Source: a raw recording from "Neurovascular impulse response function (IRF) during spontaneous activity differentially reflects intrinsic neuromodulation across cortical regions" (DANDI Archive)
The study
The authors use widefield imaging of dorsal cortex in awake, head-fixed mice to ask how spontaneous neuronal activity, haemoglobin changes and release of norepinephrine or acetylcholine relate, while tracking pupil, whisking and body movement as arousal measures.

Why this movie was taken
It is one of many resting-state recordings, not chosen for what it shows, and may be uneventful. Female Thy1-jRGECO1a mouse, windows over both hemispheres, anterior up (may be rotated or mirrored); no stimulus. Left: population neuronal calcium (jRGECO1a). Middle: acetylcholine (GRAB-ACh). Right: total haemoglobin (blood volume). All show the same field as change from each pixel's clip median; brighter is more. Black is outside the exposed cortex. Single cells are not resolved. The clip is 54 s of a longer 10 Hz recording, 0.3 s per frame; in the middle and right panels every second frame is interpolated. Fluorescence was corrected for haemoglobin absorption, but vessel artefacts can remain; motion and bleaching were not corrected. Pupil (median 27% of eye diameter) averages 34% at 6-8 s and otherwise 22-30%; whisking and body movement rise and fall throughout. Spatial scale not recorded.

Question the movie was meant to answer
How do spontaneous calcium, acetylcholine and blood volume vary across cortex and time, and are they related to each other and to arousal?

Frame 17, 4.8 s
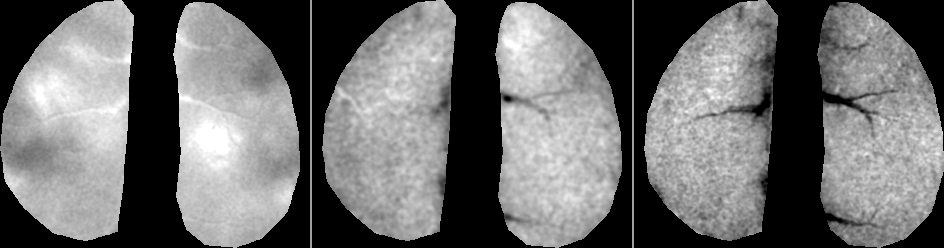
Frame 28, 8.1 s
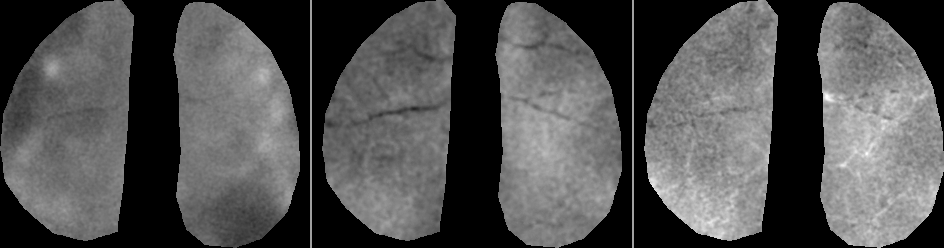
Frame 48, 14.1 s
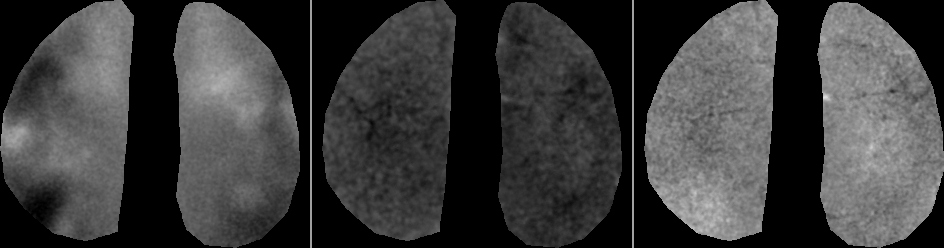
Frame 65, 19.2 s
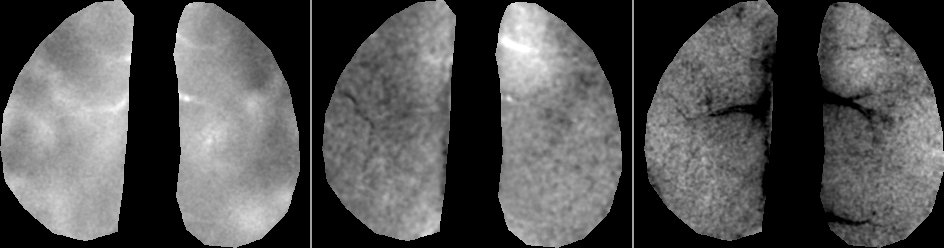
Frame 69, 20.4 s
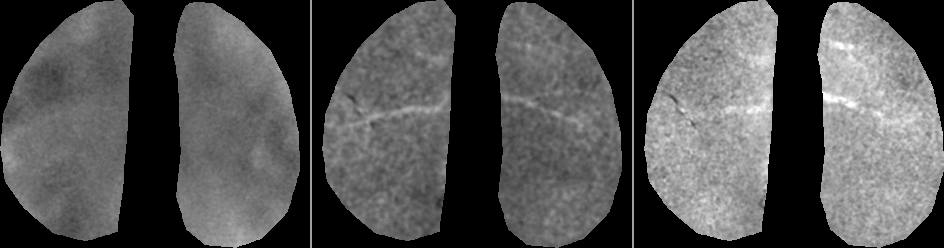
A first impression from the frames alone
The same posterolateral patch repeatedly drops out while neighbouring cortex stays active. Frames: a sharply bounded patch of very low calcium recurs at nearly the same left posterolateral place at 3.0, 9.0, 13.8-14.1, 16.8, 21.6, 25.8-26.1 and 51.9-52.2 s, sometimes with a right partner (9.0, 26.1 s). Lateral cortex just in front is often strongly active. Most cases fall in low-acetylcholine periods. Inference: one area, probably visual, may enter down states more readily than its neighbours when cholinergic tone is low, a form of area-specific local sleep. Its sharp border suggests an areal boundary rather than a drifting wave.

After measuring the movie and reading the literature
Visual-area lows mostly follow brain-wide lows
A patch at the back outer edge of a mouse's cortex, probably visual cortex, often dipped to low activity in the same place, but at all 19 dips measured the cortex as a whole was also below its usual level, so these 54 seconds do not show one area falling asleep alone.

What could not be tested comes first: no atlas or retinotopic map shows that this is visual cortex, no electrophysiology shows silent neurons, and no eyelid or gaze trace excludes visual input. The source paper was not found.

The patch is real. It is low at all ten frames measured from the reader's list, and its lows are the second deepest of 49 parcels. Of 19 troughs, 13 have compact footprints in nearly the same place and 6 merge with other lows; the border is gradual.

The claim that it drops out alone does not hold as a rule. Whole-cortex calcium was below its median at 19 of 19 troughs, also with the patch region left out, the lateral neighbour at 18 of 19, and the right partner was low at 18 of 19 against a base rate of 31%. Active-neighbour frames exist but are few. The trace swings about equally up and down, 17 peaks to 19 troughs, with no sign of two states. The display clips the deepest frames to black, which exaggerates the patch to the eye and could also hide a low tail from these tests.

Low acetylcholine accompanies 17 of 19 troughs. The correlation is 0.77 for the patch and 0.78 for the whole cortex. Within this movie the remainder is not significant. Pooling four acetylcholine movies from two mice does leave a small one on the left (mean r 0.16, p 0.003), which goes against a purely global account. But the right homologue shows none (-0.05), and 13 of 50 parcels pass the same test, so it is not special to this patch. Selective lows favour low acetylcholine in this mouse and not in the other, while a lateral region shows that bias in all four.

In other movies the parcel ranks 3rd, 9th, 10th and 28th of 46-49 for depth of lows, so it recurs in 3 of 4 and clearly only in the same mouse. The norepinephrine movie is a counter-case: its selective lows come with active lateral cortex.

Processing could contribute. The clip is 54 s of 600 s, each pixel is centred on its own clip median, calcium keeps every third frame, and half the acetylcholine frames are interpolated; correlations used only the real ones, while trough and tercile counts include interpolated ones. Crosstalk at zero lag is untested. Local blood volume following calcium is modest support for a neuronal signal.

The nearest paper opened, PMC6510533, describes large, mostly bilateral spontaneous fluctuations in awake mouse cortex; PMC11177117 reports high resting calcium-acetylcholine correlation. I read this as an ordinary high-amplitude parcel riding on cortical state, about 75% likely.

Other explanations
1. Area-specific lowering when ACh is low (the reader's view), about 12%. For: pooled left residual r 0.16, p 0.003, positive in 4 of 4 ACh movies; selective lows by ACh tercile 10/9/3 and 16/3/3 in this mouse. Against: the right homologue has none (mean r -0.05, p 0.88), and 13 of 50 parcels pass p<0.05, including medial and parietal ones, so it is neither bilateral nor unique (regressing out the mean pushes some parcels positive by construction). Terciles in the other mouse are 6/8/8 and 9/7/6; a lateral ROI shows 16/2/4, 15/3/4, 13/6/3, 11/7/4. Down states need electrophysiology; none exists here.
2. Visual input, gaze or blinks, about 8%. No gaze or eyelid trace, so not testable. Bilateral lows and body-movement correlation (patch 0.52, cortex 0.48) do not exclude it.
3. Haemoglobin residue, motion, illumination or channel crosstalk, about 5%. Smooth footprint and a local blood-volume rise 1.2 s after calcium (r 0.29, uncorrected p 0.012, best of three lags; 0.17 at the other two, not significant) argue against an artefact in calcium. Zero-lag calcium-ACh correlation could include crosstalk; untested.

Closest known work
Nearest: PMC6510533 (opened, passages). Same: large, mostly bilateral spontaneous fluctuations in awake widefield calcium and voltage, less bilateral in monocular V1. Differs: no ACh, no analysis of local lows in the passages seen. Left as new: only the recurrence of lows at this parcel and a small pooled left-sided ACh residual.
PMC11177117 (opened, passages): high resting calcium-ACh correlation, example in secondary motor cortex. Same indicators; differs in area.
PMC5883328 (opened, passages): arousal affects V1 and barrel cortex voltage differently; no ACh.
PMC9722264 (opened, passages): slow-wave against persistent states, noting slow waves can be local and occur in awake rest; experiments mainly under anaesthesia.
PMC13251989 (opened, passages): ACh follows face movement and pupil in sensory and prefrontal cortex; no calcium maps in passages seen.
PMC10238096 (not opened, abstract): cholinergic axon state signal shared over dorsal cortex. PMC12632314 (not opened, abstract): induced local ON/OFF periods in awake mice.

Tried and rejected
Needed but not possible: atlas or retinotopic borders, eyelid state, electrophysiological silence, crosstalk control. Run: single-movie residual ACh test (not significant), pooled test (left significant, right not), unconditioned parcel ranking, bimodality, clipping check, base rates. Rejected: left-only dropout; active neighbours as the rule; two-state distribution. The mirror-image high and low maps (r -0.95) are partly forced by the selection and no longer used as evidence. Drifting wave: patch sub-blocks correlate best at zero lag, but 0.3 s sampling cannot exclude fast waves. Variance-normalised patch-minus-lateral difference against ACh: r 0.12, p 0.17; unnormalised 0.57, p 0.013, inflated by amplitude.

